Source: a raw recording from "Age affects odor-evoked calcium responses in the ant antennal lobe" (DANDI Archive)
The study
The authors image odour responses in the antennal lobe of living clonal raider ants (Ooceraea biroi), about two weeks old (nurse-like) or two months old (forager-like), given general odorants, alarm pheromones or paraffin oil solvent, to ask whether odour coding differs with age.

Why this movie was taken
It is one of many recordings in that comparison, not chosen for what it shows: an 18-day-old worker given 48% 3-hexanone, a general odorant, triggered from 2.4 to 7.4 s. GCaMP6s reports calcium in Orco-positive olfactory sensory axons in the glomeruli (two-photon, right lobe; up lateral, right anterior, though the picture may be rotated or mirrored). Top row: mean of 4 planes 25-70 µm deep; bottom: 4 planes 85-130 µm deep, with separate contrast. Left: fluorescence. Right: dF/F against the first 3 volumes (dark grey no change, brighter a rise, black a fall). 40 volumes, 1.21 s apart, 0 to 47.18 s; 0.385 µm per pixel. Only 8 of 33 planes are used, so other glomeruli are missed. Planes are aligned in x and y only; depth shifts can cause flicker or mottling, and bleaching is uncorrected.

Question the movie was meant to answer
Does calcium in the lobe change around the odour stimulus and, if so, where, when and for how long, as distinct from movement or bleaching?

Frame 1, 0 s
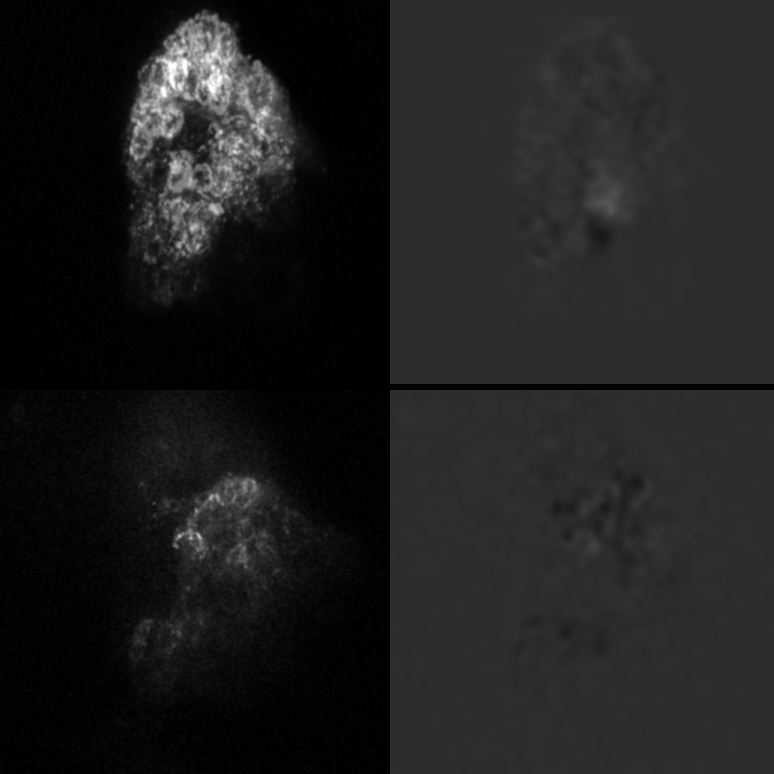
The right antennal lobe is at rest, about two seconds before the odour trigger. The sensor reports only the axon terminals of Orco-positive olfactory sensory neurons, whose cell bodies lie in the antenna. In ants, as in other insects, each of these neurons typically expresses one main odorant receptor with Orco, and neurons sharing a receptor converge on one glomerulus. Odour binding depolarises the dendrites, and spikes reaching the terminals let calcium in, driving transmitter release onto projection neurons and local interneurons, which are unlabelled here. 3-Hexanone should therefore raise GCaMP6s fluorescence only in glomeruli whose receptors it activates, directly or through spread of activity.

The terminals pack the shallow planes into many small glomeruli, several with bright rims and dimmer centres, around a dark hollow that is probably core neuropil or tract lacking these axons. Deeper glomeruli look sparser and dimmer, partly from depth. Resting brightness reflects sensor amount and axon density as well as calcium, so bright glomeruli are not necessarily active.

No odour response can exist yet. One shallow spot is slightly raised beside a lowered one, a pairing that suggests small tissue movement, although spontaneous activity remains possible. The deep mottling also fits movement. This volume belongs to the baseline itself.

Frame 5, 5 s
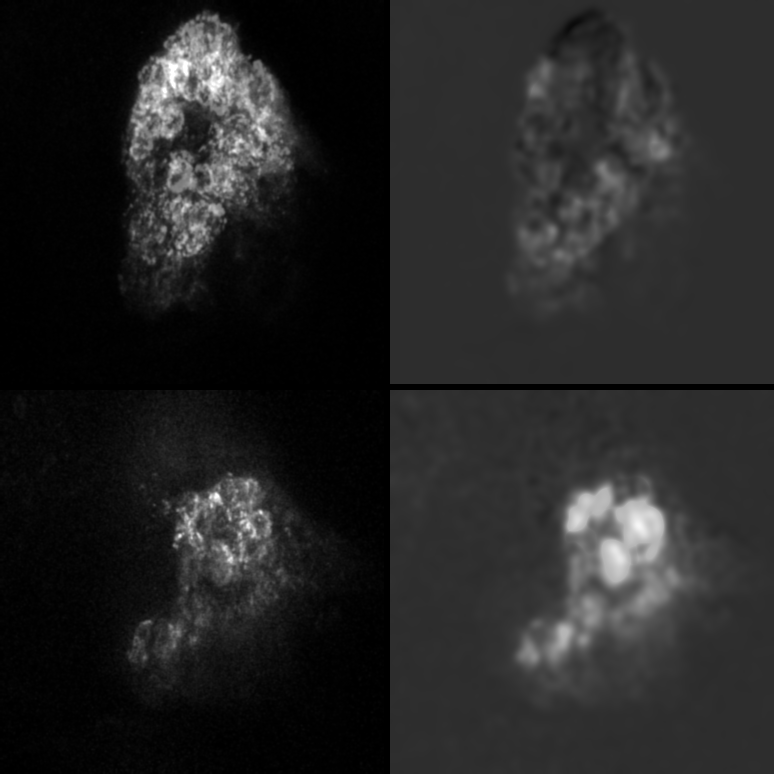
The 3-hexanone response has begun: calcium is rising in the terminals of a subset of deep glomeruli. It is weak about 1.2 s after the trigger and strong one volume later, probably reflecting odour travel to the antenna, building spike rates and the slow rise of GCaMP6s.

The strongest rises fill compact, glomerulus-sized patches in the main deep cluster, while neighbours and a separate posterior-medial group rise less. Such a graded pattern is expected if several receptor types bind this ketone with different strengths. At 48%, weaker receptors may also be recruited, although lateral excitation cannot be excluded.

Tissue movement alone is a poor explanation for the deep signal, because the rises come without comparable falls beside them. Yet some resting rims have faded as other outlines appeared, so a small depth shift may contribute. The shallow glomeruli show weaker, patchy rises, with a fall along the lateral edge; that fits movement better than inhibition, but some rises may be real.

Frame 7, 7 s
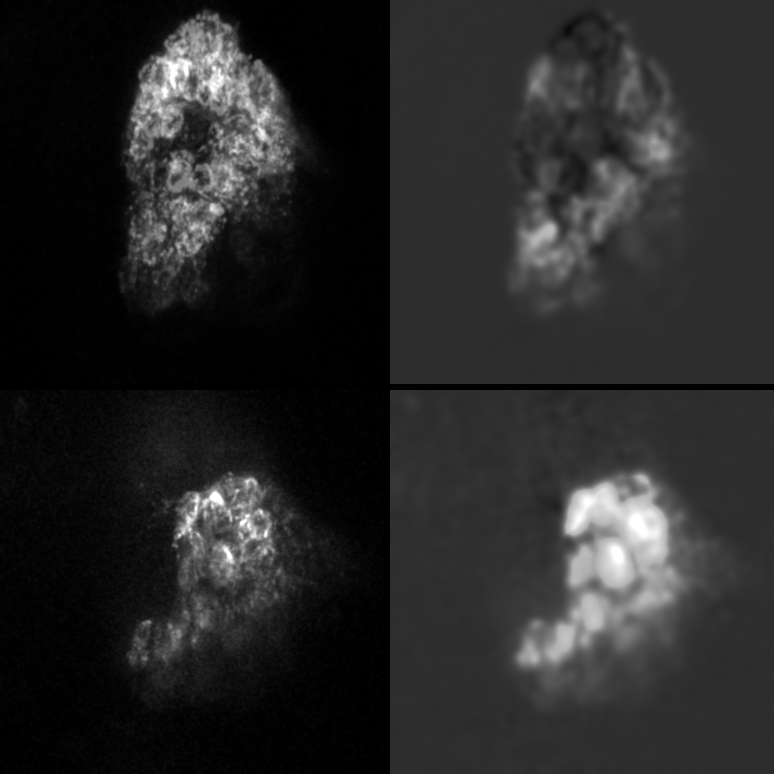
Calcium is still building in the deep terminals while the odour valve remains open, and more glomeruli have joined the response. The first strong responders keep brightening, but two glomeruli that were weak at 5 s, one posterior and one medial to the bright central one, have filled in step by step into distinct patches. The posterior-medial group gains less. These laggards probably receive slower or weaker drive, from lower-affinity receptors or odour still accumulating at the antenna, and GCaMP6s adds its own lag by summing calcium from successive spikes. No deep glomerulus visibly declines, so receptor adaptation or presynaptic inhibition has not yet outweighed the input.

In the shallow planes, three separate patches have strengthened steadily at fixed sites: posterior-medial most, to about 50% above baseline, then anterior, and posterior-lateral least. Their shared timing makes real responses there likely, weaker than those in the deep terminals. Yet areas near the hollow have darkened as glomerular outlines there changed, which suggests a depth shift and keeps inhibition unproven.

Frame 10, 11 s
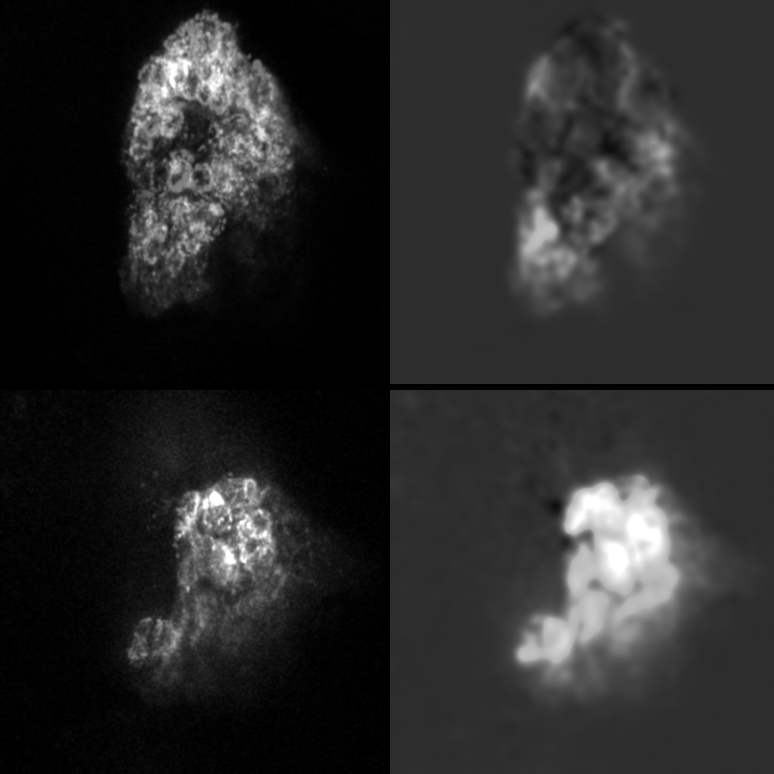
The valve has been shut for more than three seconds, yet the deep terminals hold more calcium than when it closed. The central glomerulus and the slower posterior-medial group have each raised their signal by about half since 7 s, and the anterior glomeruli by about a quarter; the change map reaches its ceiling over the brightest terminals, so their cores look steadier than they are. Slow GCaMP6s build-up could lift the signal for a short time, but a continued gain suggests that receptor neurons are still firing, probably because 3-hexanone lingers in the airstream or on the antenna. Much of the gain in the main cluster came in one step at 8 s, partly lost again one volume later, while the posterior-medial outlines changed and the anterior-medial band flickered. A depth shift may therefore exaggerate it. Small falls beside the posterior edge fit movement too.

In the shallow planes, the posterior-medial patch has strengthened further, and the anterior and posterior-lateral patches stay raised at their own sites, supporting real responses in several shallow glomeruli. The rise nearer the middle of the lobe fragments instead. The posterior-medial patch lies roughly above the deep posterior-medial group, so the two may share a responding region, though the planes between them are missing.

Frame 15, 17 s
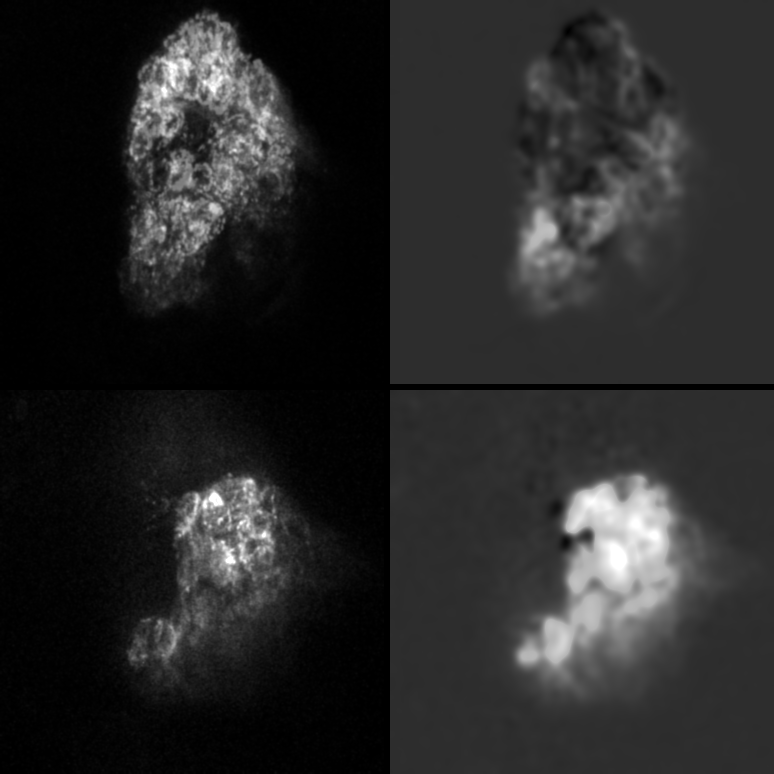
The deep response has just begun to fall after a plateau that lasted from about 8 to 16 s. Almost ten seconds after the valve shut, terminals throughout the main cluster and the posterior-medial group still hold roughly 80 to 90% of their peak signal. The late-filling posterior-medial group has lost no more than the strongest early responders, so the start of the decline gives no sign that weaker receptors drop out first. A common cause is likelier, such as residual 3-hexanone clearing from the antenna or receptors adapting to it. Such persistence probably outlasts GCaMP6s decay alone, suggesting continued firing or slow calcium removal from the terminals.

Part of the loss may be movement. Most regions dipped together in this last volume, the anterior-medial band by about a quarter, and the fall at the posterior edge has deepened and cut into the cluster while glomerular outlines there changed, as a depth shift would produce.

In the shallow planes, the posterior-medial patch stays strongly raised, whereas the anterior and posterior-lateral patches are fading smoothly in place, as real responses should. The rise nearer mid-lobe breaks up and re-forms between volumes. The lateral tip has darkened; bleaching, depth shift or reduced resting calcium could each explain it, so inhibition remains unproven.

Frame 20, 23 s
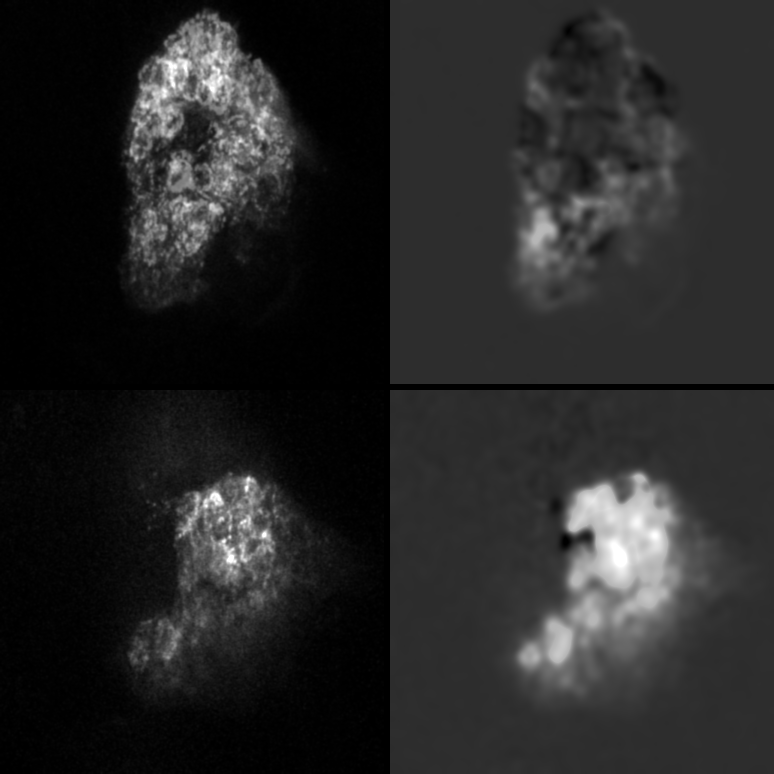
The odour response is draining from the terminals slowly and unevenly. Nearly 16 seconds after the valve shut, the central glomerulus has lost about a fifth of its peak signal, although its core still looks bright because it has stayed near the ceiling of the change map. The anterior glomeruli and the posterior-medial group have both fallen to about 70% of peak. The posterior part of the lateral group, the glomerulus behind the central one and the terminals linking the main cluster to the posterior-medial group have fallen furthest, to a little over 60%. Strong early responders and weaker late ones are thus found on both sides, so receptor affinity alone does not explain the order; clearance rate, residual odour and depth drift could all contribute. Bleaching would lower fluorescence, so it cannot account for the persistent rise.

The fall at the posterior edge stays in one place and remains deep while nearby resting outlines fade, which fits slow depth drift better than inhibition.

In the shallow planes, the posterior-medial patch is now weakening at its original site, and the anterior patch has lost about half of its remaining rise since 17 s, as genuine fading responses should. The mid-lobe rise has broken into adjoining rises and falls, so movement probably contributes strongly there.

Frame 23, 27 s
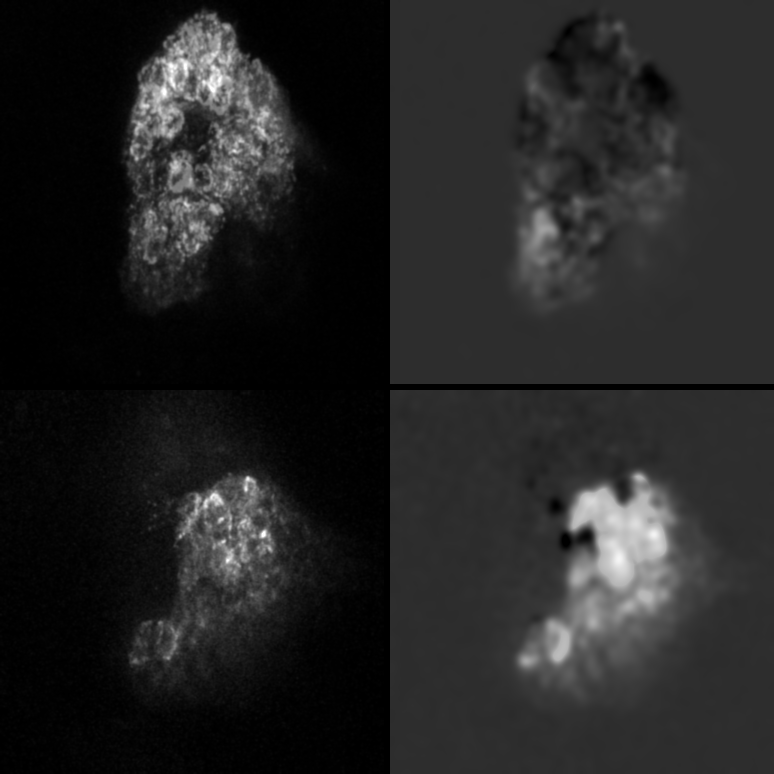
Calcium is now falling clearly and almost in parallel across the deep terminals. Just over 19 seconds after the valve shut, the central, anterior and posterior-medial groups are each down to roughly half of their peak signal, and the lateral glomeruli to slightly less. The central glomerulus has lost its brightest core step by step, with its steepest losses at 24 to 25 s, when the other regions also dropped. A shared decline points to a shared cause, probably receptor drive weakening as residual 3-hexanone clears, although a small depth shift could sharpen a step that is common to all regions.

The shape of the posterior-medial group is harder to read. Its larger patch has changed from filled to a crescent as a ring-shaped outline sharpened in the resting tissue and a small fall appeared beside it. Depth drift probably reshaped it, so its loss cannot all be calcium clearance. The nearby posterior falls vary between volumes, again favouring movement over inhibition.

In the shallow planes, the posterior-medial patch keeps fading in place, and the anterior and posterior-lateral patches are nearly back to baseline, as real responses would be. The mid-lobe rise has largely gone, and the anterior-lateral fall has deepened, perhaps through drift or bleaching.

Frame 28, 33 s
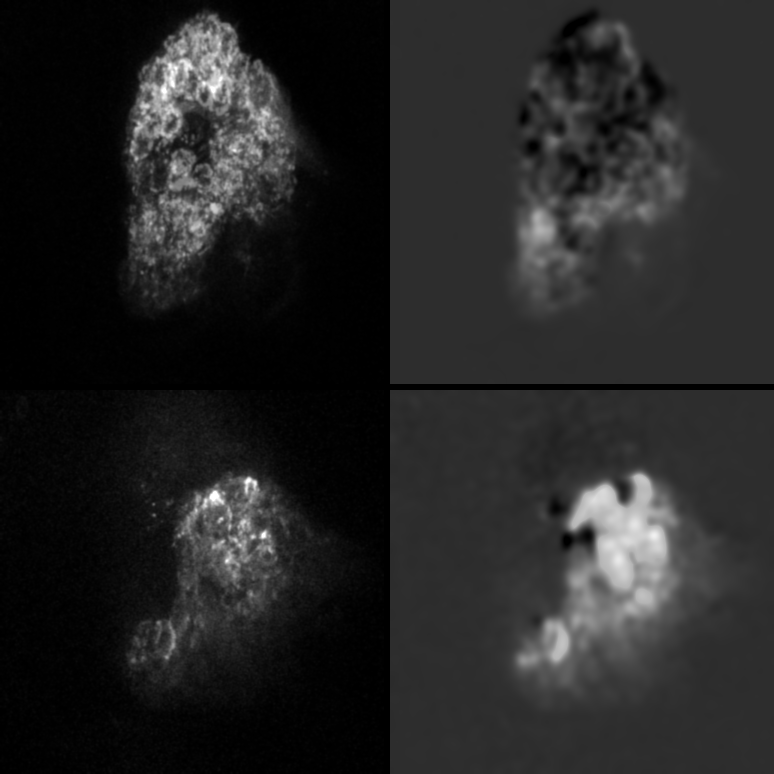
Calcium in the deep terminals has stopped falling for now: from 27 to 33 s the central, anterior and posterior-medial groups stay close to half of their peak signal, about 25 seconds after the valve shut. The central glomerulus dims only slightly, while the anterior glomeruli, the terminals linking them to the posterior-medial group and a medial patch hold or gain a little. A pause might mean that residual 3-hexanone is still driving the receptor neurons, but movement is probably masking a continued decline. One lateral-tip patch grew as resting outlines there brightened, and several deep sites gained at 30 to 31 s, just as the shallow tissue shifted, so drift is likelier than renewed firing.

The shallow planes are now probably dominated by movement. From 30 s, a band of rises formed along the medial edge while falls spread across the lateral half. Labelled specks also appeared inside the hollow and new bright spots near the medial edge, as expected if different tissue entered these planes. The posterior-medial patch has stopped fading and slightly regained strength, so its level no longer tracks calcium clearance alone.

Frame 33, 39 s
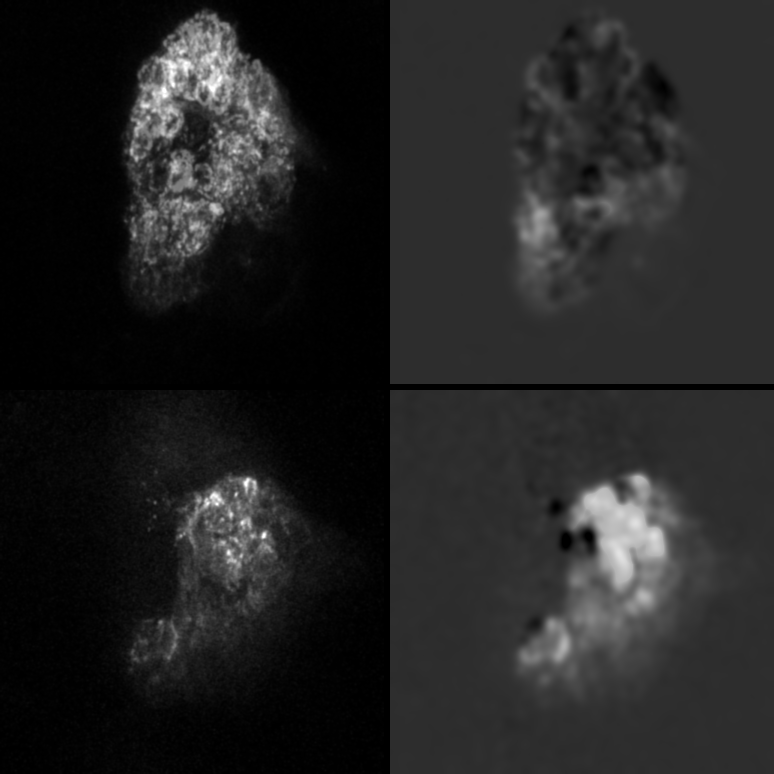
Calcium is still draining from the deep terminals almost 32 seconds after the valve shut, but the core of the response persists. The central glomerulus has dimmed and narrowed, and the anterior and medial glomeruli have weakened over several volumes. Residual 3-hexanone probably sustains some firing, alongside slow calcium clearance. The lateral-tip patch that grew earlier has shrunk as its bright resting spot faded, supporting drift rather than renewed firing. The posterior-medial crescent has dimmed and become more ring-like while outlines there changed, so movement still affects its shape.

The shallow tissue shifted abruptly between 35 and 36 s, partly back toward its baseline position. The specks in the hollow thinned, most lateral falls eased and the medial-edge rises weakened together. Such widespread, opposite changes within one volume fit movement better than inhibition being lifted. The mild fall that remains could include bleaching. The posterior-medial patch survived this shift at the same site, favouring a lingering real response there, though its level remains uncertain.

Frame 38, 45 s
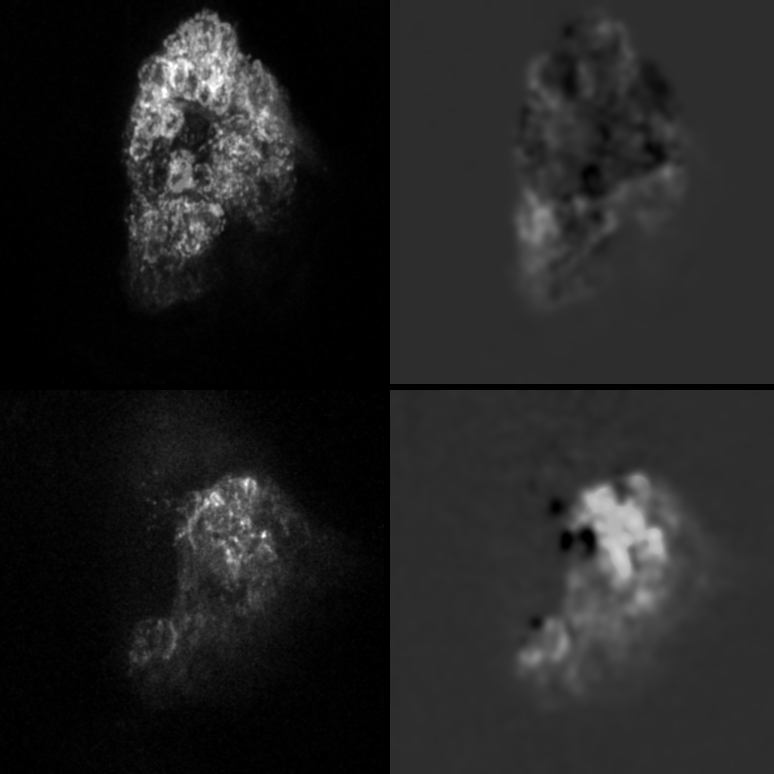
The deep response is decaying very slowly: nearly 38 seconds after the valve shut, the strongest terminals still hold calcium well above baseline. The central glomerulus and its medial extension have dimmed and narrowed a little, and the lateral-tip and medial patches have weakened. Part of this is probably movement, because the main cluster broke up abruptly at 44 s and partly refilled one volume later, faster than a steady drain of calcium would predict. The net decline still suits fading receptor drive plus slow clearance. The posterior-medial crescent changed little beyond slight dimming, and the posterior falls stayed fixed, as a lasting depth offset would leave them.

The shallow tissue shifted again at 44 s, when a sharp fall appeared on the anterior side against a narrow rise. Such a paired edge favours displacement over inhibition. The mid-lobe rise recovered and then faded, so it remains unreliable, whereas the posterior-medial patch persists in place, though smaller and weaker, consistent with a waning response.

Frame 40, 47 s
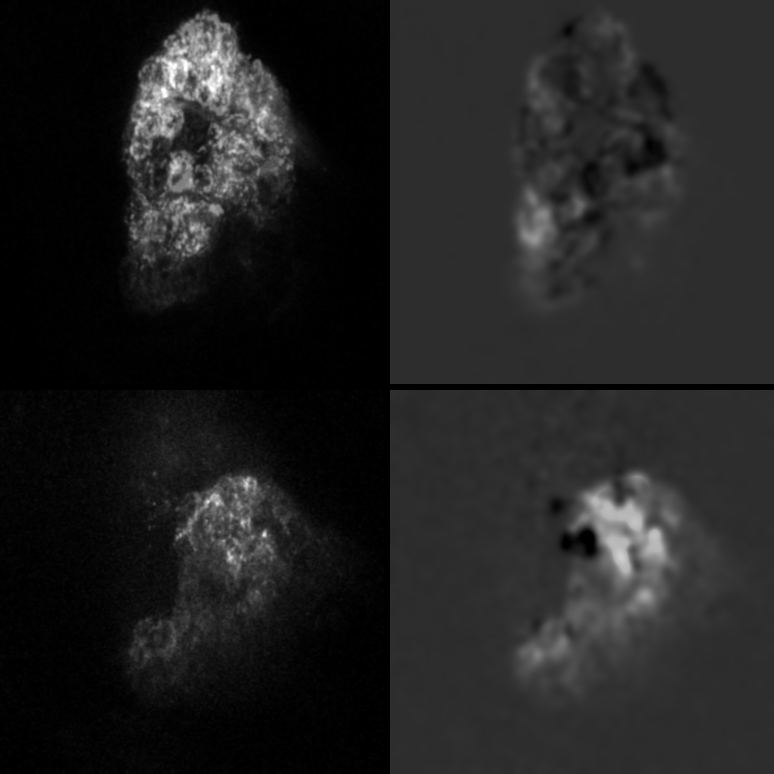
The recording ends with the odour response unfinished: almost 40 seconds after the valve shut, the central, anterior and lateral deep terminals still hold calcium well above baseline. They barely changed at 46 s, then the main cluster thinned and the posterior-medial crescent blurred together in the last volume. The resting ring there lost definition at the same moment and the posterior falls merged, so this step is probably movement, like the break-up at 44 s, and should not be counted as calcium clearance. A medial patch brightened at 46 s and dimmed again, which is no evidence of renewed firing.

The shallow posterior-medial patch again survives in place, while falls at the lateral tip and anterior side come and go within single volumes, favouring movement over inhibition.

Overall, the deep response's timing and glomerular pattern support odour-evoked calcium entry. Its long tail probably reflects lingering 3-hexanone and slow clearance, which this movie cannot separate.

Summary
Orco-positive olfactory sensory neurons carry odour information from the antenna to the antennal lobe, where, as known from other insects, axons sharing a receptor converge on one glomerulus. Spikes admit calcium into their terminals, which GCaMP6s reports. At 0 s the lobe was at rest. After the trigger at 2.4 s, calcium began rising within about 1.2 s and was strong in a subset of deep glomeruli by 5 s. More glomeruli joined by 7 s. After the valve shut, central, anterior and posterior-medial groups all gained further, reaching a plateau from about 8 to 16 s. They then declined almost in parallel, to roughly half of peak by 27 s, paused until about 33 s while the tissue shifted, and declined again. At 47 s the deep terminals kept roughly a quarter of their peak rise. Three shallow patches, posterior-medial, anterior and posterior-lateral, responded more weakly; the last two were nearly back to baseline by 27 s. Lingering odour and slow calcium clearance probably prolonged the response.

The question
Yes for the deep planes, and partly for the shallow ones. Calcium clearly rises with the odour in the deep main cluster and posterior-medial group: it is absent at 0 s, strong at 5 s, highest from about 8 to 16 s, and weaker but present at 39 and 47 s. Bleaching cannot produce a rise. In a solvent trial from the same ant, the same deep sites showed no comparable rise and ended about 10 to 25% below baseline, so valve, airflow and movement do not explain the response. The three shallow patches rose at onset and mostly faded smoothly in place, so they probably respond too. The mid-lobe rise and most shallow changes from 30 s suggest movement; bleaching may add to the falls, and inhibition is unproven. The response's end was not recorded, and without other odours in this ant, specificity for 3-hexanone is not shown.

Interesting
1. Calcium outlasts the valve by almost 40 seconds in the deep glomeruli, and slow tails recur in a second 3-hexanone trial from this ant and in two other young ants. Persistence is fairly certain; its cause is not. Lingering odour is one candidate, yet Drosophila receptor-neuron axons can give prolonged calcium responses even when odour pulses end sharply (PMC5960692). Measuring odour at the antenna with a photoionisation detector, while recording antennal neurons, would separate these.

2. The response is modest and patchy here, but in the second trial from the same ant the deep signal rose several times further and most of the shallow lobe joined. Delivered dose, adaptation from earlier odours or imaging depth could differ between trials; confidence in any one cause is low. Repeated trials in known order, with odour measured and every plane aligned in depth, would tell.

3. A bright rim at the deep posterior edge at rest is no longer recognisable by 11 s, and a fixed fall lies there to 47 s. The same site also fell in the solvent trial, so odour is not required: drift and bleaching are likelier than local inhibition. Confidence is moderate. A calcium-insensitive second fluorophore would test this.

